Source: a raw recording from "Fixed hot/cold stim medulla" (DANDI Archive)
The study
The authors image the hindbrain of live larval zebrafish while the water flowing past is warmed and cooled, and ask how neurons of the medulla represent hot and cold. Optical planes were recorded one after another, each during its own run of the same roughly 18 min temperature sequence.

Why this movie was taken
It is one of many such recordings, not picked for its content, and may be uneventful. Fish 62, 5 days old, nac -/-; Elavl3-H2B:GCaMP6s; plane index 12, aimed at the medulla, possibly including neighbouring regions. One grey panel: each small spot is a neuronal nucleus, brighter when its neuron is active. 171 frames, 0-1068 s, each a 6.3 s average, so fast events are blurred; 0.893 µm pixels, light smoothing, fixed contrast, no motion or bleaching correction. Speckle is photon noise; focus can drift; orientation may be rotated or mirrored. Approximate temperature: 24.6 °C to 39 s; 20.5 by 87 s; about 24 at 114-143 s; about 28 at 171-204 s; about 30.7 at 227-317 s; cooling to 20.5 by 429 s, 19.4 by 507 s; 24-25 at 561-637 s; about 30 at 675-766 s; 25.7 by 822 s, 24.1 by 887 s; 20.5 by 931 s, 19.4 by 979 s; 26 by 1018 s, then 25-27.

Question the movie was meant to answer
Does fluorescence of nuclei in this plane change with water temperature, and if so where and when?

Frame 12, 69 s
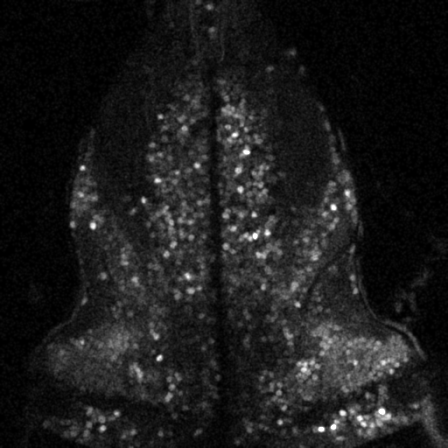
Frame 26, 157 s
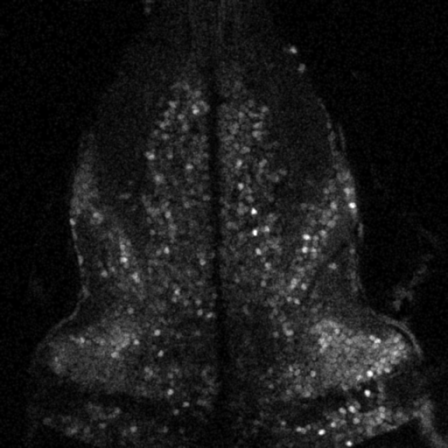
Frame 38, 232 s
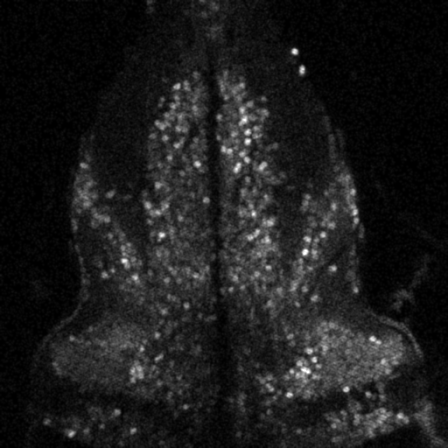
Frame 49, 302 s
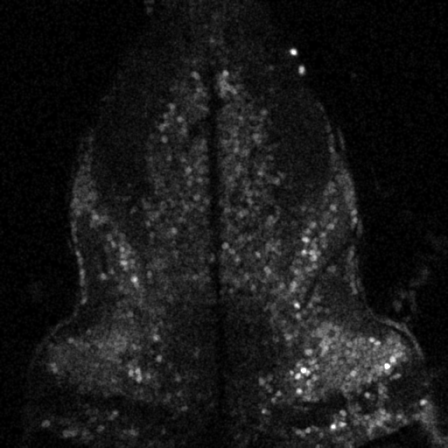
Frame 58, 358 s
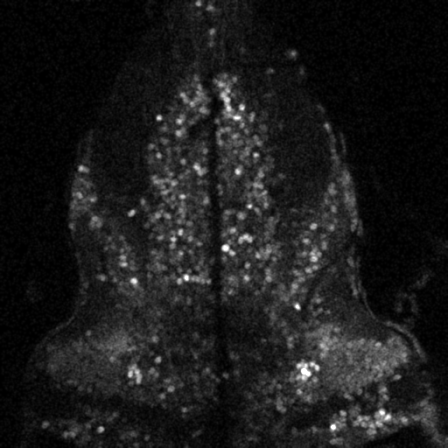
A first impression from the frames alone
The lateral neuron's state near 24 °C depends on thermal history. Seen: the nucleus is bright near 24.6 °C at 25 s and near 24 °C at 880 s, after slow cooling from warmth, but dim near 24 °C at 119-151 s and 578-635 s, after rewarming from cold. It also switches on at different temperatures in the two long coolings: by about 804 s near 27 °C, but only around 402-408 s near 23 °C. The notes call it quieted by warmth, but a fixed threshold does not fit. Inference: it may carry recent thermal history, through adaptation, slow inhibition after warming, or a latched state. The main rival is depth, because the plane also sits differently after warming than after cooling.

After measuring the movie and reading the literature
Cold-responsive brainstem cell depends on whether water cooled or warmed
In a baby zebrafish brain, one cold-responsive cell is brighter at 22 °C when the water is cooling than when it is warming, as are most cold-responsive cells in six recordings from three fish, but its switching on at a warmer temperature in the second long cooling is a one-off that nothing tested here explains.

What could not be tested comes first: the sequence was run once per plane, with two long coolings, no behavioural record and no calcium-insensitive label. Cause and mechanism below are inference.

The first reader described the pixels well. The bright nucleus in the lateral strip is not a thermometer with one threshold. Near 24-25 °C it is about 0.45 at the start, 0.24 after the first rewarming, 0.26 during the first long cooling, 0.38 and flickering after the second rewarming, and 0.55-0.68 during the second cooling. The first cooling is thus as dim as the rewarmings at 24 °C, which speaks against a pure direction loop. At 22 °C the loop is clean: 3 of 3 coolings bright, 3 of 3 rewarmings dim.

Depth was the main rival. Surrounding texture in the first cooling matches the second as well as the plateau matches itself (0.85-0.89 against 0.87), yet near 26 °C the cell is 2.3 times brighter the second time; seven neighbours change 0.74- to 1.84-fold, the largest directly adjacent. Focus does not explain that difference. Rewarming frames match less well (0.70-0.81), so there depth may contribute. Averaging to 6.3 s cannot make differences lasting tens of seconds; indicator lag has the wrong sign; saturation understates the contrast; this excerpt is essentially the whole run, a single optical plane.

Two phenomena seem present. The direction difference is common: at about 22 °C 482, 582 and 552 of 644 cold-responsive nuclei, in six recordings from three fish, are brighter on cooling than on rewarming; near 24-25 °C it is 493 of 644, and 106 of 128 where local depth could be matched. Those cells are not independent samples. Warm-responsive nuclei often reverse (253 of 322), but so do neutral ones (132 of 184), so I draw nothing from that. The simplest inference is level plus direction coding, with suppression after warming. The nearest paper opened reports relative coding of cooling in mouse cortex; cool fibres quieted by warming are also known.

The second, switch-on at 27.1 °C in the second cooling against 22.9 °C in the first, belongs to this cell: 1 of 545 cold nuclei in the other movies resembles it, 47 show the reverse, and median onset shifts have mixed signs across movies. Within the main movie 68% of cold cells lean the same way at 26 °C, so a run-wide state may contribute. An adaptation model, fitted in-sample or on the first part only, predicts no such difference. Variability or internal state is the safest inference; a latched memory is possible but undemonstrated.

No source paper was found, and the record reports no such result. Repeated and shuffled ramps with tail recording and a depth label would decide it.

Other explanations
Focal depth: does not explain the cooling-1 vs cooling-2 difference (0.85-0.89 match). May contribute to rewarm dimness (0.70-0.81), ~15% as its main cause. In four movies few cells could be depth-matched (1-26).
Latched state or sensitisation by the earlier cold: not a population rule; not excluded for this cell (~20%).
Simple adaptation to preceding temperature as cause of the onset difference: ~10%; it failed in-sample and held-out.
Run-wide state change: 68% of main-movie cold cells shift the same way, weakly; ~15%, overlapping with the state reading. A sudden brainwide event at 804-810 s is not supported: 12% of nuclei jump >20% per frame, vs 29% at 402-408 s.
Nuclear indicator lag: would dim the cell on cooling and brighten it on rewarming, the opposite sign; rejected.
General brightness offset: neutral nuclei are dimmer on the second-cooling plateau (132 of 184), so the warm-cell reversal may be partly this; the cold-cell increase runs against it.
Bleaching: 0.055 to 0.051 mean, wrong sign; rejected.
Clock error: onsets differ by ~47 s from ramp start; other cells show no common shift; <5%.
Two nuclei at one position: spot stays within ~1 px in the matched frames; ~5%.

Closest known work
Nearest: PMC9946826 (opened in passages), mouse cortex; cooling encoded as relative change, warming more as absolute temperature, with transient and sustained cool neurons. Same: cool responses follow change, not only level. Differs: mouse cortex, fast steps.
PMC7272120 (opened in passages): mouse cool-sensitive C-fibres whose ongoing firing rises on cooling and falls on warming. Differs: primary afferents; no matched-temperature loop in the passages read.
PMC10624821 (opened in passages): fly cells from non-adapting thermometers to rate-sensitive ON/OFF. Differs: cells studied respond to both directions.
PMC4843090 (opened, searched terms not matched; opening): cockroach receptors excited by cooling, inhibited by warming.
Left as new: the count in zebrafish hindbrain nuclei, and one cell's unexplained onset shift. No zebrafish medulla paper on thermal history was found; earlier zebrafish heat work is recalled only from memory, a lead.

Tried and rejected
Went against the reading: target dim at 24 °C in cooling 1; in-sample adaptation tau 20 s, R2 0.73, predicts cooling-1 onset at 26.3 °C instead of 22.9 °C; warm cells reverse in 253 of 322 but only 21 of 40 in plane 2, and neutral cells shift the same way (132 of 184), so I do not claim warm cells have their own loop. On the stricter test (plateau above both rewarmings) the fractions are only 0.57-0.88.
Search for the same onset shift: main 2 of 99 including the target (the other, at (335,219), is 12 px away and may share signal), 3 of 99 reversed; other movies 1 of 545, 47 reversed.
Left partner: best whole-trace correlations 0.76 at (92,225) and 0.72 at (84,206), neither counted target-like.

